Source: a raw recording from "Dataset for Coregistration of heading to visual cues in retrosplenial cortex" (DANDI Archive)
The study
The authors image calcium activity in mouse retrosplenial cortex, in local neurons or incoming axons, and ask how this region aligns the sense of heading with visual landmarks. Awake mice are head-fixed inside an air-floated circular chamber with visual cues on its wall. A motor turns the chamber and the mouse walks along with the floor, so heading relative to the cues changes while the head stays still.

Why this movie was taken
It is one of many recordings across mice and cue conditions, not chosen for what it shows. Female mouse SKKS090 (TITL-GCaMP6s, Slc17a7-Cre) expresses GCaMP6s in excitatory neurons; cell bodies and neuropil are imaged by two-photon at 920 nm, and brighter means more calcium, as when a neuron fires. One grey fluorescence panel, 2.18 µm per pixel. 180 frames, 0.3 s apart, 0 to 53.7 s, an excerpt of a longer recording. Chamber still 0.0-3.8 s; turning at about 20 degrees/s 3.9-53.7 s; back at the starting heading at 22.4 and 40.5 s. Lighting during the clip is not recorded. Three raw frames averaged per frame, 2x2 binning, light smoothing, fixed contrast; no motion or bleaching correction. The view may be rotated or mirrored.

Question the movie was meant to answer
Does the fluorescence of individual cells or neuropil vary with chamber movement or heading, and if so, where and when?

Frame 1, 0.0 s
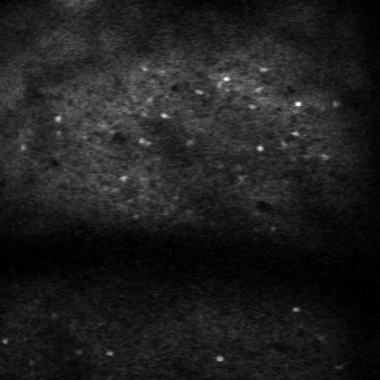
These are excitatory neurons of the mouse retrosplenial cortex, a midline area that receives heading signals from the anterior thalamus and visual input from cortex. In other recordings, some retrosplenial neurons fire when the animal faces a particular direction, and others respond to landmarks or turning. Spikes let calcium in through voltage-gated channels, and GCaMP6s reports this by brightening within a few hundred milliseconds and fading over a second or more, so at 20 degrees/s a brief burst would be smeared across tens of degrees of heading. The coming rotation tests whether cells follow movement itself or recur at the same heading on successive laps.

For now the chamber is still, and activity looks sparse: a few dozen compact somata stand out from a diffuse glow of neuropil, the mesh of dendrites and axons, which is strongest on one side of a broad dark band. That band is probably the shadow of the superior sagittal sinus, whose blood absorbs light, with the other hemisphere beyond it. Small dark patches in the neuropil are probably vessels or silent somata. The brightest cells may be firing, but one frame cannot separate recent spiking from high resting calcium or heavy indicator expression; only fluctuations over time will.

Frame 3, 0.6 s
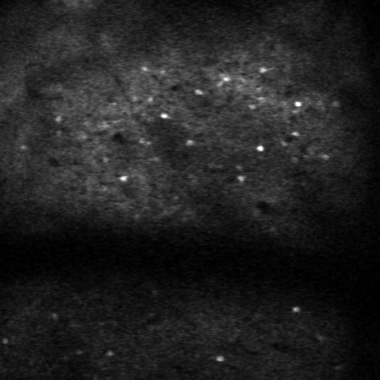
Several retrosplenial neurons appear to gain calcium while others lose it, although the chamber is still and the heading fixed, so neither rotation nor a change of heading can explain it. A soma toward the sinus side of the brighter hemisphere climbs from barely visible at 0.0 s to distinct by 0.6 s, and a few others brighten steadily, as GCaMP6s would after new spikes. Meanwhile a soma near the lateral edge of the group and a close pair nearer its centre fade, consistent with calcium being cleared after earlier firing.

Such mixed, cell-by-cell changes argue against a global arousal signal. However, several vessel-like dark patches also change outline, and a thin process appears beside one soma, so a small axial shift of the brain could be moving cells into and out of focus. Spontaneous firing is therefore plausible but not proven. The neuropil brightens by about 8%, but so does the far hemisphere, so this is a field-wide change that need not be local calcium. This flicker sets the baseline for judging responses to turning.

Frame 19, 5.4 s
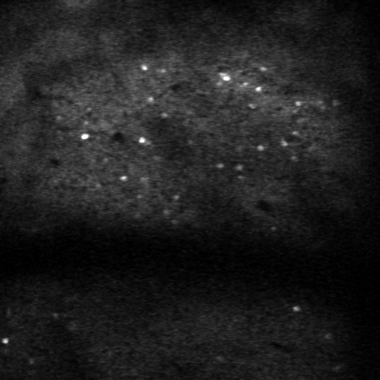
The active set of retrosplenial neurons turns over, and much of that change begins before the chamber moves. Several somata bright at 0.6 s, including one near the centre of the group, lose calcium from about 3.0 s, as GCaMP6s would after firing stops. One soma near the edge of the group brightens at 2.1-3.0 s and is fading by 3.9 s, a transient that peaks at fixed heading. A close neighbour rises in its place, faint at 3.0 s, distinct at 3.9 s and among the brightest by 5.4 s, after roughly 30 degrees of turning.

Neighbours change in opposite directions over seconds while the dark vessel-like patches hold their place, so spontaneous firing now looks likelier than a focus shift for these cells. A few somata, including one in the far hemisphere, brighten around or after motion onset, but one onset cannot separate turning, walking, heading or chance. The neuropil shows no rise at motion onset: it brightens while the chamber is still, peaks near 2.7 s and is about 13% lower by 5.4 s. The far hemisphere and even the sinus shadow follow it, so this looks field-wide (light, blood absorption or scattered glow) rather than recruitment by movement.

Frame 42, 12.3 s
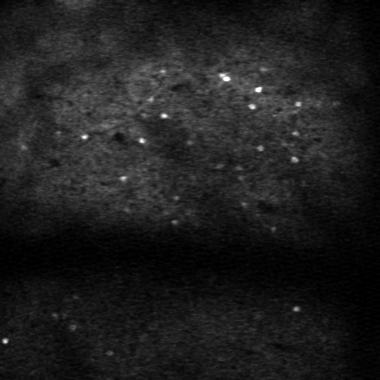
Individual retrosplenial neurons gain and lose calcium on separate schedules as the chamber turns from roughly 30 to 165 degrees, without a shared response to movement. One bright soma far from the sinus loses about half its signal by 6.6 s, recovers much of it by 7.8 s and then fades. Its close neighbour rises at about 8.1 s, stays bright through 11.4 s and then fades. Two others, one nearer the centre of the group, climb over several seconds and are among the brightest by 12.3 s, which suggests repeated or sustained spiking. Successive activation over this arc fits heading preference, but spontaneous firing turned over similarly before motion; the return to these headings will test this.

Faster fluctuations are largely movement. Near 6.0, 7.8 and 11.1 s one scattered set of somata dims while another brightens, and the fine texture of the surrounding neuropil changes in step, as when the brain rocks through the focal plane. The tissue also slides sideways by up to about 3 µm, near 11.4 s, far more than at rest, probably because the mouse is walking. Opposite changes between cells are therefore not proof of firing on this time scale. The neuropil shows no sustained rise, so there is still no sign of broad recruitment.

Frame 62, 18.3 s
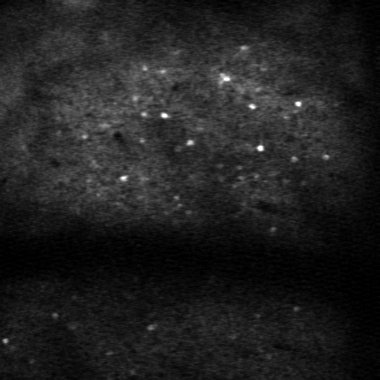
Retrosplenial neurons keep handing activity from cell to cell as heading moves from about 165 to 280 degrees, with rises and falls spread across the arc. Two somata bright at 12.3 s lose most of their signal by 14.4 s, as calcium clears after firing. A neighbour of one of them is brightest from about 15.3 to 17.4 s, while another soma farther toward the sinus climbs from 16.2 s to become one of the brightest by 18.3 s. A soma nearer the centre of the group rises more gradually, which suggests accumulating spikes. This staggering fits different preferred headings, but the first lap is incomplete, so independent spontaneous firing fits equally well.

The last step is less secure: by 18.3 s several faint somata and a process-like extension beside the bright pair are visible, and a dark vessel-like patch has changed outline, so a focus shift probably contributes. Sustained neuropil recruitment is still not evident.

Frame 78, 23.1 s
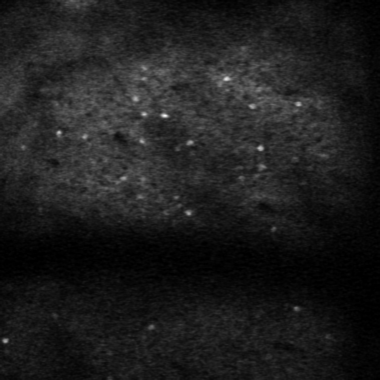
Retrosplenial neurons complete the first lap with more turnover but no population surge as the starting heading returns at 22.4 s. The clearest lasting gains come from two somata: one near the lateral end, which rises steeply at 21.9-22.2 s, and one toward the sinus, which climbs from nothing between 21.9 and 23.1 s. Both fit a burst of spikes near this heading. A soma near the sinus gains calcium by 19.2 s and holds it, and one in the far hemisphere peaks at 19.2-19.8 s. These separate timings fit distinct heading preferences, but one pass cannot establish them; recurrence on the second lap can.

Two close neighbours also appear to fire in turn: one rises from 19.8 s, peaks near 21.6 s and fades, while the next is faint at 20.7 s and peaks at 22.2 s. That handover coincides with a strong tissue movement between 21.6 and 22.8 s, in which the neuropil texture changes and other somata also dim or brighten in opposite sets, so focus may have exchanged the two. One member of the bright pair fades by 21.6 s while an adjacent process persists, and several bright somata are dimmer together by 23.1 s, probably for the same reason. The neuropil stays near its earlier level.

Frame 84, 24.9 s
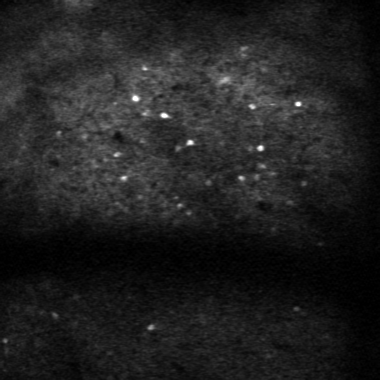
Early in the second lap, from about 14 to 50 degrees past the starting heading, retrosplenial neurons again recruit some cells while silencing others. A soma in the upper part of the group, far from the sinus, climbs steadily from 23.4 s, is among the brightest by 24.3 s and stays there, which suggests a burst or sustained spiking holding calcium high. A soma near the centre rises mostly by 24.0 s and also holds. Another near the sinus dims gradually, and one emerges abruptly at 24.9 s. In the far hemisphere one soma brightens while two fade.

Opposite changes do not exclude a focus shift here, because the tissue is swinging back from the movement at 22.8 s and several of the rises recover from the shared dimming at 23.1 s. Firing is better supported for the upper soma, which exceeds its earlier peak, and for the abrupt newcomer, which was not detectable before. These headings were last passed around 4.6-6.6 s; matched by position, none of the upper soma, the central soma or the newcomer was bright then, so these gains do not repeat at the same heading. The neuropil shows no sustained change beyond field-wide fluctuation.

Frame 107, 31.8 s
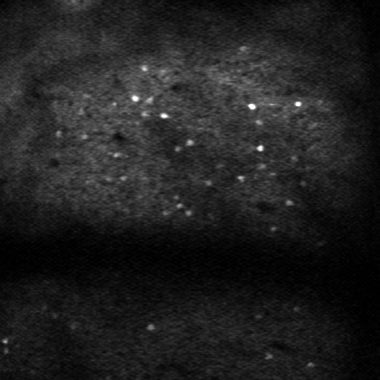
Retrosplenial neurons keep changing partners as heading moves from about 50 to 190 degrees on the second lap. The soma near the centre that had held its calcium drops at 27.3 s but rebounds at 28.5 and 30.3 s, a modest net decline rather than a clean stop, and one closer to the sinus dips by 26.1 s and largely recovers by 27.3 s. The clearest single event is a soma in the brighter hemisphere that climbs from about 28 s, peaks near 30.3 s and is fading by 31.8 s, as after a train of spikes. A soma far from the sinus is brightest at 27.3 and 30.0-30.6 s with dips between, so sustained firing over this arc is only possible. Two others emerge around 29.4 s and persist, while two in the far hemisphere are visible from 28.2 s onward.

Several bright cells stay bright across this arc, so they are broadly active or simply carry high baseline signal. The diffuse patch noted at 24.9 s becomes compact at 26.1 and 28.2 s and blurs between, in step with tissue movement, so that apparent loss was probably defocus. Slow axial drift may also expose some new cells. The neuropil shows no sustained rise.

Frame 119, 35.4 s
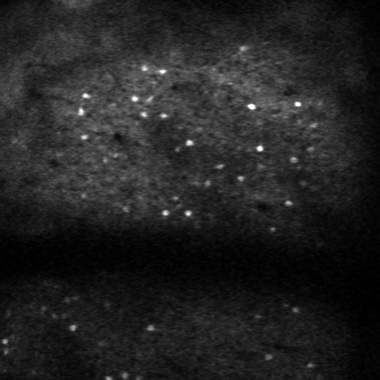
Retrosplenial neurons recruit an unusually large set of cells as heading moves from about 190 to 260 degrees on the second lap. One soma far from the sinus and another beside the sinus become prominent by 33.0 s and stay bright, as if firing began there and continued. The latter's close neighbour follows at 34.2 s, while a soma just above them fades. At the lateral end of the group, two somata climb from faint at 33.0 s to bright by 35.4 s, suggesting accumulating spikes.

Around 34.2 s several cells emerge together, including some in the far hemisphere, so a shared input or heading signal is possible. However, a process sharpens beside one soma and a vessel-like patch lengthens by 35.4 s, so axial movement probably contributes. Opposing losses and little change in the neuropil argue against a global surge. Matched by position, the soma far from the sinus also jumped at about 210 degrees on lap one (14.7 s), the same heading at which it now rises. It was bright on lap one from about 82 to 160 degrees as well, when the second lap left it dim, and the tissue was displaced at 14.7 s, so this is a candidate for heading preference but not clear tuning.

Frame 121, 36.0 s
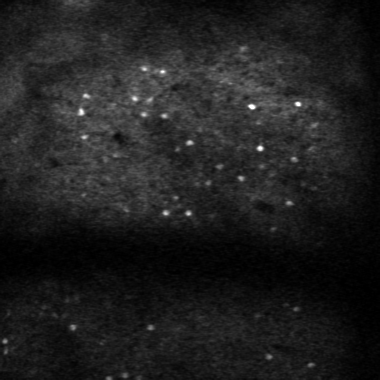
Retrosplenial neurons keep essentially the same active set as heading moves from about 260 to 270 degrees on the second lap, with no clear new recruitment. The brightest somata far from the sinus and the pair beside it persist, which fits continued firing, slow GCaMP6s decay or high baseline signal. At the edge of the group, one of two close neighbours dims while the other stays bright, so their calcium may be diverging.

Most other change is a modest shared dimming, including somata in the far hemisphere. The neuropil and the sinus shadow fall by about a tenth over the same 0.6 s, so much of this dimming is a field-wide drop in brightness rather than calcium leaving many cells at once. The process-like structure beside one soma looks rounder at 35.7 s and elongated again by 36.0 s, a reversal better explained by tissue movement than calcium. Field-wide brightness was high at 35.4 s, so it may have helped weak cells to show in the large recruitment I described then.

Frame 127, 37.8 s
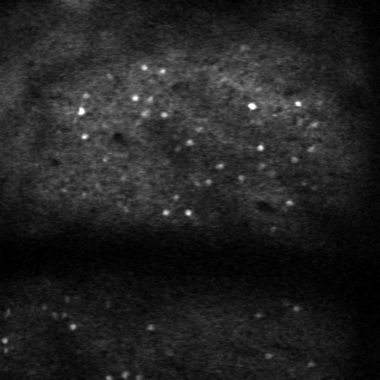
Retrosplenial neurons keep most of their active set as heading moves from about 270 to 306 degrees on the second lap, while a few cells change on their own schedules. Near one end of the group, a soma loses calcium steadily and is faint by 37.5-37.8 s. Its close neighbour dips at 37.2 s, then becomes one of the brightest, so the two diverge as suggested at 36.0 s, and different inputs probably drive them. A small soma closer to the sinus emerges from 36.6 s, peaks around 37.2-37.5 s and fades, as after a few spikes. Another near the centre appears at 37.2 s and is weakening by 37.8 s.

Several bright cells dim together at 36.9 s and recover. The whole field, including the neuropil and the sinus shadow, follows the same course and brightens by nearly a fifth from 36.9 to 37.8 s, which inflates many of the late gains, including those in the far hemisphere; one soma turning diffuse by 37.8 s adds some focus shift. These headings were passed at about 17.9-19.7 s. Matched by position, neither the small soma nor the rising neighbour was bright then, and the central one was only weakly visible, so these events do not repeat at the same heading.

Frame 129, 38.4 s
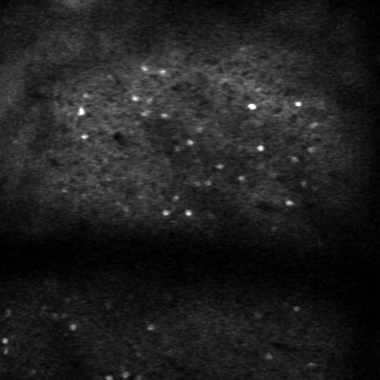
Retrosplenial neurons show no clear new recruitment as heading moves from about 306 to 318 degrees on the second lap; the same core set stays active. The brightest soma far from the sinus, its neighbour toward the lateral end and the pair beside the sinus all persist, which fits continued firing, slow GCaMP6s decay or high baseline signal.

Many other somata weaken together within 0.3-0.6 s, including a cluster far from the sinus and several in the far hemisphere. The neuropil, the far hemisphere's background and the sinus shadow all fall by about a tenth in the same interval, and relative to that fall the typical soma hardly changes. Most of the dimming is therefore a field-wide loss of brightness, not calcium being cleared from many cells at once. A few cells fall further: the small soma closer to the sinus that peaked at 37.2-37.5 s keeps fading, as GCaMP6s would after a few spikes. This short arc adds no evidence for heading tuning.

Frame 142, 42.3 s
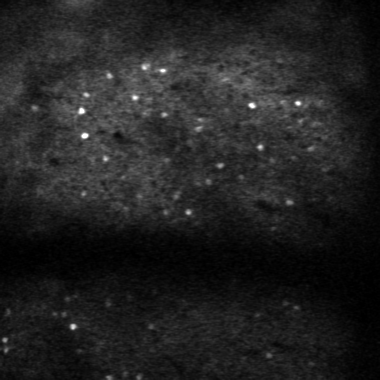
Retrosplenial neurons exchange part of their active set as heading moves from about 318 degrees through the starting heading at 40.5 s to 36 degrees on the third lap, again without a surge there. Near the centre of the group, one soma loses calcium progressively from 39.0 s and is almost gone by 42.3 s, while a close pair just above it emerges from 39.6 s and stays visible, as if one cell stopped firing while its neighbours started. One member of the pair beside the sinus dims gradually and is faint by 42.3 s, but its partner persists. A soma beside a dark vessel-like patch keeps gaining calcium and is among the brightest by 41.4 s; one in the far hemisphere roughly doubles by 40.2 s and holds, while another there fades.

These lasting changes outrun the tissue movement and favour cell-specific firing. The shared dip near 39.6 s and a process-bearing soma that looks rounder by 42.3 s suggest some focus shift as well. The neuropil shows only small field-wide fluctuation. The somata that emerged at the previous return to the starting heading do not do so here. The one beside the vessel-like patch is bright now and was bright early on lap one, yet was dim at the start of lap two, so a fixed preferred heading does not explain it.

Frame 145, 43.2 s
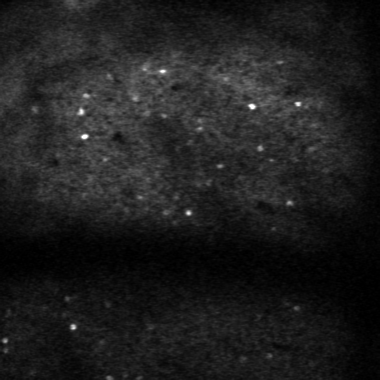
Many retrosplenial somata look dimmer together as heading moves from about 36 to 54 degrees on the third lap, partly because the whole field darkens. The neuropil, the far hemisphere and the sinus shadow fall by about a tenth between 42.3 and 43.2 s. Relative to that fall the close pair near the centre holds its signal, and several of the brightest somata, including one beside the sinus, stay bright or gain, which fits continued firing, though saturated signal could hide modest losses.

Some somata lose far more than a tenth. Two far from the sinus drop to about half, one abruptly by 42.6 s and one gradually, and a third halves by 42.6-43.2 s. The tissue was displaced at 42.3 s and moves back, so the abrupt loss may be a change of position or focus, whereas the gradual one fits GCaMP6s decaying after spiking stops. The second lap brought clear gains around these headings, including a strong rise in the very soma that now fades gradually. That mismatch weighs against heading tuning in that cell.

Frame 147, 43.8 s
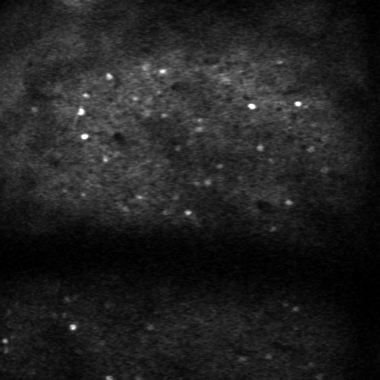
Several retrosplenial neurons reappear as heading moves from about 54 to 66 degrees on the third lap, largely because the whole field brightens again, with firing likely in a few cells. The clearest gain is in a soma far from the sinus, which nearly triples in two successive steps, fast enough for GCaMP6s after a burst. It had been fairly bright at 42.3 s, so it may also have slipped out of focus and returned.

The neuropil, the far hemisphere and the sinus shadow recover the tenth they lost at 43.2 s, and faint somata emerge at scattered sites accordingly. Somata in the brighter hemisphere gain a little more than this, a thin process comes into view beside a bright neighbour, and a vessel-like patch near the sinus becomes rounder and darker, so a small tissue movement probably contributes. The close pair near the centre and the far hemisphere change little beyond the field-wide gain. The neuropil's rise is shared with the sinus shadow, so it is not evidence of a population response, and nothing here shows heading tuning.

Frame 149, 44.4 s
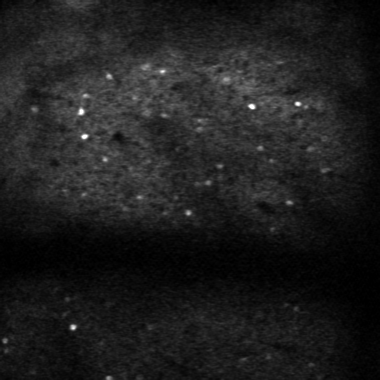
Retrosplenial neurons show no convincing new firing as heading moves from about 66 to 78 degrees on the third lap. The brightest somata far from the sinus and the main bright cell in the far hemisphere persist, while many weaker cells dim by 44.4 s in both hemispheres. The neuropil and the sinus shadow dim with them by about a tenth, undoing the earlier rebound, so most of this is again a field-wide drop rather than calcium clearance. The process that came into view at 43.8 s fades from beside its soma, a faint cell near the centre becomes a ring-like outline, and a vessel-like patch darkens, so slight tissue movement may add to it.

Against this trend, a soma far from the sinus grows from a vague patch into a rounded one over two steps, consistent with a few spikes or with entering focus. The first lap passed 78 degrees at 7.8 s during a strong tissue movement, when about as many somata brightened as dimmed, so the two passes do not share a response and give no evidence for heading tuning.

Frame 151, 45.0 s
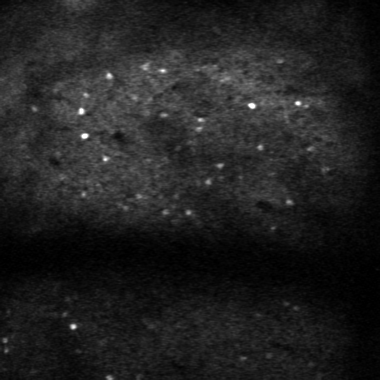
Several retrosplenial neurons gain signal as heading moves from about 78 to 90 degrees on the third lap, mostly between 44.7 and 45.0 s, and firing is likely in some of them. The close pair near the centre becomes distinct, with one member nearly doubling in a single step, and a soma near the sinus that had gone faint reappears beside its persistent partner at close to twice its signal. A soma near the lateral group also brightens.

The whole field, including the neuropil and the sinus shadow, brightens by only about a tenth over this interval, so it cannot account for gains of this size, and a burst could raise GCaMP6s this fast. Some tissue movement remains possible, because a rounded patch far from the sinus blurs, a neighbouring soma becomes irregular and process-like, the ring-like outline near the centre fades, and the tissue shifts by about a micrometre. The brightest somata persist. The soma beside the sinus was dim when the chamber passed these headings on lap one, so its gain is not a clear heading preference.

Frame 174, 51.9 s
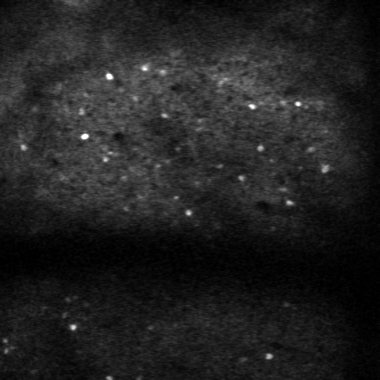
Retrosplenial neurons hand activity from one group to another as heading moves from about 90 to 228 degrees on the third lap. Several somata near the sinus gain calcium together by 46.2 s; most then fade over 1-4 s, while one persists. The central pair peaks then too and is weak from 48.6 s, and a bright soma toward one end of the group holds until about 49.2 s and then declines. In contrast, a soma far from the sinus dips at 47.4 s, then climbs to become one of the brightest by 50.7-51.9 s, as a neighbour brightens. One far-hemisphere soma emerges at 48.0-48.6 s and stays.

The size and duration of these changes exceed the fast tissue movement, which fits cell-specific firing. A vessel-like patch looks similar at 45.0 and 49.5 s, yet the pair is much weaker, so it probably did clear calcium. Some new cells at 51.9 s may reflect focus. A far-from-sinus soma rose near 210 degrees on laps one and two, but by position it is a different cell from the one climbing now and it does not rise at that heading on this lap, so its recurrence fails here. Neuropil shows no sustained rise.

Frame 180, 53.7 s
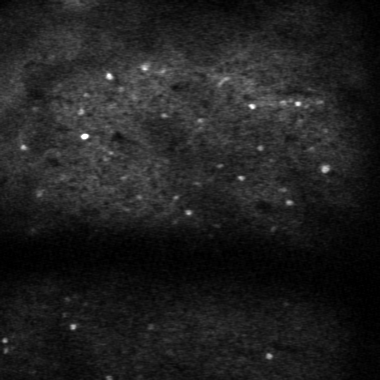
Retrosplenial neurons make a few cell-specific changes as heading moves from about 228 to 264 degrees on the third lap, while most of the bright set persists. In a close pair of somata, the brighter cell fades stepwise from 52.2 s and is faint by 53.7 s, a pace that fits GCaMP6s clearing calcium after firing stops. At one lateral end of the group, a soma becomes brighter and rounder from 53.1 s and stays so, suggesting renewed spiking or entry into focus. Matched by position, it was dark at these headings on lap two, and the two somata that rose then lie at the opposite end and do not repeat their rise, so neither event recurs with heading.

Other changes are less secure: one bright soma dips at 52.5-52.8 s and recovers along with a tissue movement, and a curved process sharpens by 53.7 s as a vessel-like patch spreads. The neuropil shows no sustained rise. Across the clip, activity varies mainly cell by cell, without clear population recruitment by turning, and with somata matched by position there is no population-wide recurrence of heading across laps.

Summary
Excitatory retrosplenial neurons admit calcium when they spike, and GCaMP6s reports this with a decay of a second or more. Throughout the movie, sparse somata brightened and faded on separate schedules above a neuropil with no sustained trend. Turnover began while the chamber was still (0.0-3.8 s), so some firing probably needed neither turning nor a change of heading. It continued through lap one (3.9-22.4 s), lap two (to 40.5 s) and part of lap three, without a population surge at motion onset or at the starting heading. Near 33-35 s an unusually large set became visible. Two other processes ride on this. The brain rocks through the focal plane every few seconds while the chamber turns, dimming one set of somata and brightening another, as at 7.8 and 22.8 s. The whole field, sinus shadow included, also fluctuates by up to about a tenth either way, which explains much of the shared dimming and recovery at 36-45 s. Slow or very large changes, as at 46-52 s, are the better evidence of cell-specific firing. Inputs carrying heading, landmarks or turning could drive such activity, but the movie does not identify them.

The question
Fluorescence varies in individual cells of both hemispheres during rest and turning, but not demonstrably with heading. With about 130 somata followed by position, activity one full turn apart is no more alike than at other offsets; simulated tuning added to a fifth of the cells would have shown clearly, so sparse or weak tuning remains possible. Comparing about 270 with 66 degrees, two somata are brighter at 270 on laps two and three, but on lap one one of them reverses and the other is dim at both. One soma far from the sinus rises at about 210 degrees on laps one and two, yet also earlier on lap one and not on lap three. Movement causes no evident broad recruitment. The neuropil peaks near 2.7 s at rest and falls around motion onset, as does the sinus shadow, so that fall cannot be assigned to calcium; its fluctuations do not repeat between laps.

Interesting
1. Apparent exchanges between neighbours can be movement. The commonest fast pattern among somata, in which opposite sets brighten and dim, is closely predicted by the texture of the neuropil away from any soma (cross-validated r about 0.9). The same holds in two other recordings. Confidence is high; a red structural marker would allow correction.

2. The visible set changes over tens of seconds, and not only by drift. A soma beside a dark vessel-like patch is faint at 0.0 s, bright from about 4 to 17 s, weak at 23.1 s and among the brightest at 53.7 s, so it has repeated active bouts unrelated to a fixed heading. Others are lost for good: where a bright soma sat at 0.0 and 23.1 s, only a curved process shows at 53.7 s. The neuropil texture also departs slowly from its starting pattern, so axial drift is likely. Confidence in the changes is high, in their causes moderate; depth tracking would separate them.

3. Five somata remain visible at 0.0, 23.1, 36.0, 43.8 and 53.7 s, and one stays especially bright, suggesting tonic firing, high resting calcium or heavy expression. Confidence in persistence is high, in its cause low. Targeted electrical recording and checking for indicator in the nucleus would help.

